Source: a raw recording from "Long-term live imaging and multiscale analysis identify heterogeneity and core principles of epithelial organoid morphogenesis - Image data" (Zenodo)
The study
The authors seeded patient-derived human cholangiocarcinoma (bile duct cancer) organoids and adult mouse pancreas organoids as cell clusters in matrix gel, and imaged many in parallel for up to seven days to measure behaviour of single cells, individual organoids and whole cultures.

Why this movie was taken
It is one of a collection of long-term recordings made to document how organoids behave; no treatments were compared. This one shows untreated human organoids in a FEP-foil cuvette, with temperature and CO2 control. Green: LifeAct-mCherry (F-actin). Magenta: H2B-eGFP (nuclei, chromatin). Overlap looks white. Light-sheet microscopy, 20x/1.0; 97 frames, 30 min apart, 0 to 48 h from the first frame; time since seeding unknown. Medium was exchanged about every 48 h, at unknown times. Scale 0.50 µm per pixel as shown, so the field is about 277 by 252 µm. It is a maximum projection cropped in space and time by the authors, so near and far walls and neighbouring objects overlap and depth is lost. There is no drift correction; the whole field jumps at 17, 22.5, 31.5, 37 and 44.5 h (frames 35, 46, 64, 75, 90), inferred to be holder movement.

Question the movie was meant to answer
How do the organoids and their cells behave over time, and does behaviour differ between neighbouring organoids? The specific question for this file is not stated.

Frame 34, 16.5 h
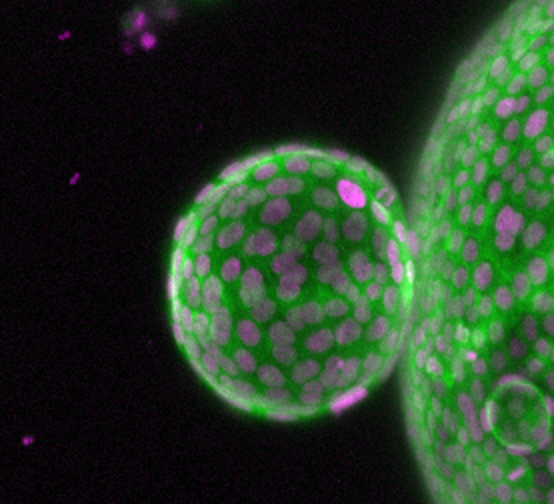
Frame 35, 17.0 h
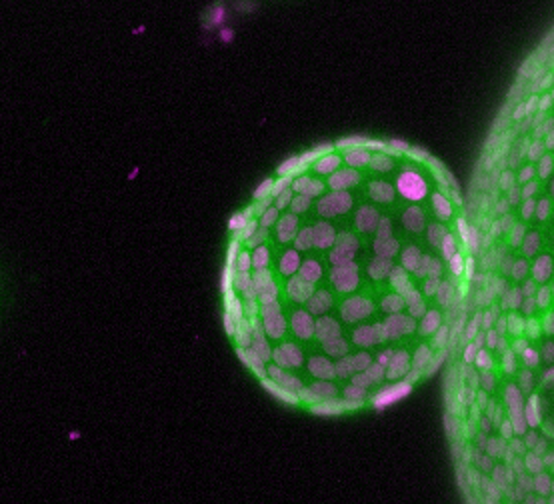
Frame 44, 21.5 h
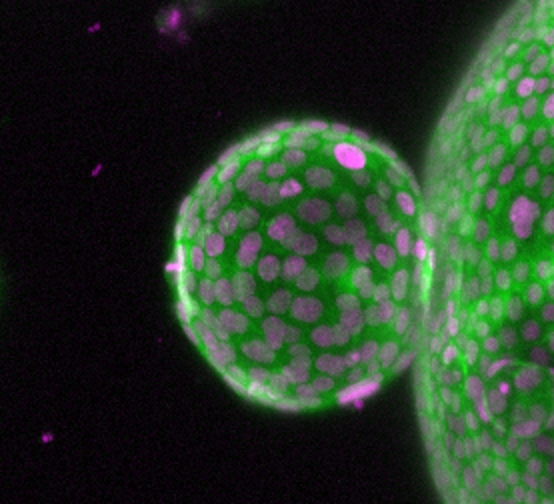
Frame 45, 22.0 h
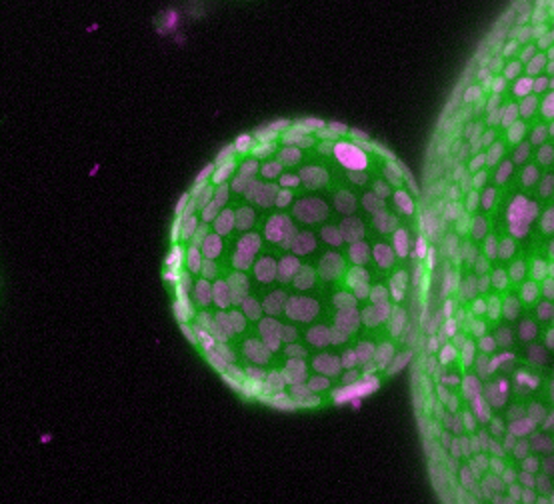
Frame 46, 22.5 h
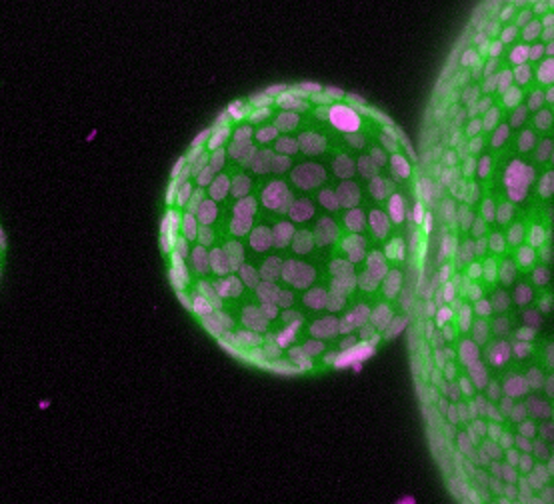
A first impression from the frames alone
The small cyst loses its F-actin ring without shrinking and may graft a distinct cell population into its neighbour. Seen: the ring with outer nuclei is complete to about 18.5-20 h, thins and is gone by 22.5 h; nuclei once flattened round up, and H2B-rich nuclei including a giant one occupy that region afterwards. Known: lumens can fuse under luminal pressure. Inference: an opening or fusion event that would mix cells of two cysts, and might explain the patchiness of the larger organoid. Whether the ring's cells became these large nuclei is not shown, and a holder jump at 22.5 h changes the view.

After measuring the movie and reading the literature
Small actin ring vanishes; fusion likely, not proven
In the one case seen, a small actin-lined ring over a large bile-duct-cancer organoid breaks up over about three hours without first shrinking, most simply by opening into its neighbour as the source paper describes for fusion, but a single flattened view cannot prove that, and nothing shows that a distinct cell population was grafted in.

What cannot be tested comes first: this is one maximum projection with no depth, so no orthogonal view, fluid tracer or lineage mark can show that two lumens joined. What follows concerns 1 ring in 1 movie.

The ring, 32-36 µm across with flattened nuclei outside it, overlies the large organoid's wall from about 3.5 h. It could be a closed small lumen or the end-on rim of a neck; these look alike in projection.

It vanishes without first shrinking. The upper-left sector falls below its stable range at 19-20 h and reaches background by 20.5 h, while the left side stays clear to 21.5 h. The whole-ring signal beats all 25 control circles to 21.5 h and is within them by 22 h, though arcs are still visible then. The last arcs go at the 22.5 h holder jump. The jump thus cannot explain the beginning, but may have tilted or hidden the end. The ring survived the earlier jump at 17 h. A black gap, inferred to be wall leaving the imaged depth, enters only at about 25 h and lies beyond the ring's former edge.

The behaviour of the rim nuclei is weaker support than it first appeared. Of three in view, one turns face-on before the jump; one rounds only at the jump, shortly before a division there; one is flat until the jump and then not seen. A faint round outline is visible at the site at 24.5-25.5 h, but no stronger than in control areas; a remaining small lumen is neither shown nor excluded.

The graft reading fails on timing. The giant nucleus lay beside the ring for hours before it weakened and stayed afterwards, and dim-actin areas were also there earlier. Nothing shows that absorbed cells differ in kind.

In hCCAO_04 a septum between two organoids breaks at about 10 h and is gone by about 13.5 h, a clear fusion; a second overlap there persists, so contact alone does not suffice. hCCAO_02 and hCCAO_06 show no fusion with a neighbour in the frames sampled.

The source paper reports fusion as frequent in these cultures, with an opening that widens into one monolayer, and rupture of structures in a large lumen. Pressure-driven lumen fusion is known in other systems. I put opening or fusion at about 60%, tilt or depth loss at 22%. What would be new is only the small-ring geometry, in one unproven case. The authors' z-stack for frames 37-52 would decide.

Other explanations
1. End-on neck already open, now widening (20%, counted in the 60%). For: actin inside, nuclei outside, no excess of nuclei within, radius 32 to 36-38 px. Against: near-constant radius for about 11 h.
2. Ring tilts or leaves the imaged depth, with the jump removing the last arcs (22%). For: final loss and rounding of the lower nucleus fall at frame 46; the faint outline at 50-52 could be the same cyst at another depth or angle. Against: one sector is lost 2-3 h earlier; the ring survived the frame-35 jump; the black gap enters at about frame 51-52 and its edge, 82-89 px from the giant nucleus, lies beyond the ring's right edge at about 72 px.
3. Fold, bud or constriction of the large organoid relaxing (12%); not separable from 1 in a projection.
4. Other, including ordinary cell turnover round the ring or contrast loss alone (6%). Local green is steady, which speaks against bleaching.
Separately, grafting of a distinct population or giant cell is not supported: the giant nucleus was there first.

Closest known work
PMC7903752 (opened in part), nearest: same culture, labels and microscope; opening between lumens, then one monolayer. Differs: shown for two touching organoids and duct-like structures. Left as new: only this single small ring on a large wall, unproven as fusion.
PMC12238380 (opened, passages): neighbouring lumens in MDCK cysts fuse by breaking the junctions between them; pressure dominates in MDCK and pancreatic spheres. Differs: lumens within one cyst, other cells.
PMC8097322 (abstract only): airway organoids engineered to fuse into tubes with a continuous lumen.

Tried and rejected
First circle fit jumped to unrelated edges after frame 44; replaced by sector ridges with null circles and matched controls. Sector maxima are biased upward, so the null reaches 27 and small values mean nothing. First giant-nucleus tracker was unstable before frame 36; template matching has weak frames (16, 49, 64). Watershed shapes merged neighbours and gave 1.1-1.4 for the lower nucleus at frames 38-40; seeded thresholds gave 1.7-3.1. My first claim that the rim cells in general turn face-on is withdrawn (1 of 3 clean). Two searches for clonal mixing by fusion gave no direct match.

